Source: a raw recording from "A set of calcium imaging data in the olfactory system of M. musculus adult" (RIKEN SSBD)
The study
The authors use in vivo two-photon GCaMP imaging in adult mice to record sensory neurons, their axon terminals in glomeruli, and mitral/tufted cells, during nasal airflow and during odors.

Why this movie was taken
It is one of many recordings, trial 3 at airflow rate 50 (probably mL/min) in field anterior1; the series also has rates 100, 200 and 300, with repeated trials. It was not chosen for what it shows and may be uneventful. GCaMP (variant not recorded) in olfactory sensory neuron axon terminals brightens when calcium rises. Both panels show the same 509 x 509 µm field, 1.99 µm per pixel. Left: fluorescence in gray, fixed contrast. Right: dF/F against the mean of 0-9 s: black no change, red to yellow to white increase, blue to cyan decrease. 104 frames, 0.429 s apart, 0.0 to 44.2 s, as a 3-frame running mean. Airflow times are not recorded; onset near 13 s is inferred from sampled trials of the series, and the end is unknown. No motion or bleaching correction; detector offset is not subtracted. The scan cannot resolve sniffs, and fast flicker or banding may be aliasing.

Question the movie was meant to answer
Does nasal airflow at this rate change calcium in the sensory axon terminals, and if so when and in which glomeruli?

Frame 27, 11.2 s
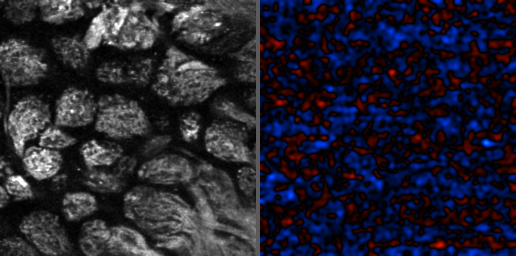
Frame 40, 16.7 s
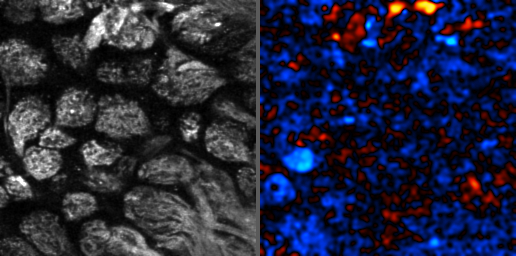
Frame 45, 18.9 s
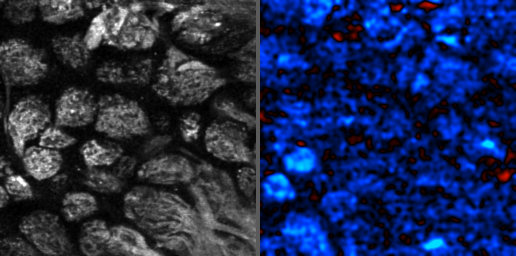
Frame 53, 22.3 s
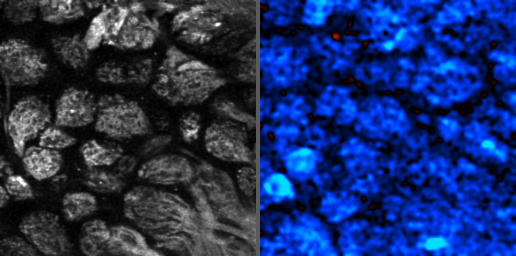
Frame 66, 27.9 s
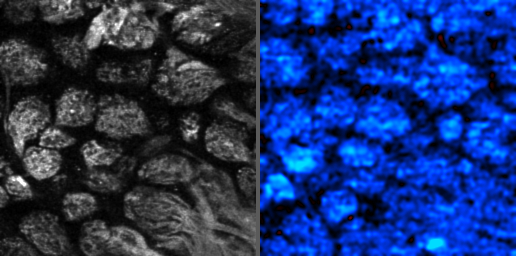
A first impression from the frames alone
Suppression builds slowly, outlasts excitation and lifts near the probable end of airflow. Seen: losses grow until about 17.6-23.6 s, while most gains are gone by 16.7-17.6 s. The small neighbour and the corner glomerulus weaken as local losses from about 26 s, while the rest of the field stays dim or deepens. Inference: suppression may report the whole airflow period and excitation mainly its onset, so the two would carry different information about nasal flow.

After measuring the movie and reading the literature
Airflow dims a few smell-nerve clusters
In all six recordings of one mouse field, three clusters of smell-nerve endings dimmed after air probably began to flow through the nose; at low flow two of them recovered around the time the air probably stopped, while the third faded back gradually with no clear link to that moment.

Two limits come first. Flow times are not recorded and duration cannot be shown to vary, so the decisive test of 'suppression reports the airflow period' cannot be run. And one of the three glomeruli, round, does not show the claimed lift at low flow.

Sensory terminals hold resting calcium that can fall. In the main movie about half of the raw loss is field-wide, but after division by weakly responding glomeruli round, small and corner are still 9%, 8% and 9% down at 21-23.5 s, when low-flow excitation has long half-fallen (15.4-15.9 s). Ranked against 15 other regions, round and small are deeper than all of them in 6 of 6 movies and corner in 5 of 6; the independently rendered right panel gives the same counts. A three-frame running mean blurs about 1.3 s and could not make this. Lateral drift is negligible; axial motion is not excluded, and small is 11% saturated.

Timing is mixed. Round halves its fall by 14.2 s, is deepest near 17 s and then relaxes; only small keeps building to about 23 s. At 24-29 s corner recovers faster than every null region in 5 of 6 movies and small in 5 of 6, two of them marginally. Round does so in 2 of 6, the higher-rate trials; at rate 50 its recovery shows no break at 24 s. Midpoints spread over 24.8-29.5 s.

The single rate-300 trial suggests the clock: excited glomeruli hold and fall together at 23.6-24.5 s, while round and small begin to recover. That this is flow offset, and shared by other trials, is inference.

The same trial limits the wider claim. Excitation there is sustained, corner falls to -6%, and two small spots suppressed in 5 of 5 lower-rate movies are excited. 'Onset versus duration' therefore describes low flow, not fixed channels. Deepening with rate is clear only for 300 against the rest in round and small, from one trial.

Cause is untested. Slow presynaptic inhibition, reduced activity in the nose, and for corner an adaptation undershoot all remain.

The source paper could not be read; its Figure 1D may already show this. The nearest paper opened, PMC13116878, describes airflow-dependent basal glomerular activity and cites inhibited glomeruli. What may be left as new is the repeatable airflow-evoked fall in three glomeruli of one field: a new case of a known kind.

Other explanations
1. Field-wide dimming, bleaching or brightness drift. For: about half of the raw loss in the main movie, and it outlasts 28 s. Against: local losses survive two different references and appear in trials without net dimming. Sufficient alone: about 3%.
2. Focus or tissue movement. For: small is partly saturated and changes texture; axial motion not measurable. Against: drift at most 0.04 px in main, round and corner keep their pixel pattern. About 7%.
3. Presynaptic (GABAB/D2) inhibition by other glomeruli. For: round and small deepen at 300; active neighbours nearby. Against: at rate 50 visible excitation is over by about 16-17 s, so sustained drive must lie out of view or inhibition must be slow. About 40%; untested.
4. Less sensory-neuron activity in the nose (ambient odour diluted, inhibitory trace in the stream, loss of rhythmic drive). For: needs no visible ongoing excitation. Against: nothing here measures it; no epithelium movie opened. About 35%; untested.
5. Adaptation undershoot. For: BL and the two spots are excited before undershooting; corner rises slightly first; round's gradual relaxation at rate 50 is unlike a flow-length signal. Against: round falls without a rise. About 10% for round, 30% for corner.
6. Haemodynamic absorption: should follow vessels rather than glomerulus outlines. About 5%; vessels not mapped.
7. Lift at 24-29 s is slow decay unrelated to offset: likely for round at rate 50; about 35% for small and corner.

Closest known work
Nearest opened: PMC13116878 (passages). Same: basal glomerular activity is partly airflow-driven; cites airflow responses of OSN axons in about 50% of glomeruli (Carey 2009, Iwata 2017) and 'Inhibited-glomeruli' with graded decreases to odorants. Differs: the passages read show no timed airflow-evoked fall in sensory terminals. Left as possibly new: that fall, its repeatability and its timing.
PMC11021479 (passages): some OSNs decrease activity to odorant mixtures; odours, not airflow.
PMC7335155 (passages): antagonism in OSN terminals and cell bodies; raises GABAB/D2 terminal suppression as an alternative; constant 100 mL/min flow.
PMC3027679 (passages): nasal flow rate reshapes rat bulb activity; mitral/tufted units and LFP.
PMC9352350 (passages): used only for the citation of Inagaki et al. 2020 on widespread inhibition in mouse OSNs, which was not opened.
PMC4585128 (not opened): habituation after 30 s odour.

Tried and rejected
Raw dF/F alone: confounded by -10 to -14% common dimming in this movie. First reference set included gL, gUL and gtop, which respond at 300 (+5, +15, -18%); a second set gives nearly the same depths. 'All three lift at offset': rejected for round at rate 50. 'Excitation is onset-only': rejected by 300_1. 'Graded with rate at every step': not shown between 50 and 100. Sigmoid fits for round at rate 50 and for small spots: unstable. Averaging: the 3-frame mean blurs by about 1.3 s and can shift onsets by a frame or so, but cannot create a 10 s loss confined to one glomerulus; right-panel colour and blur are not the source, because the left panel shows it. 200_2 and 100_3 not opened (limit reached).

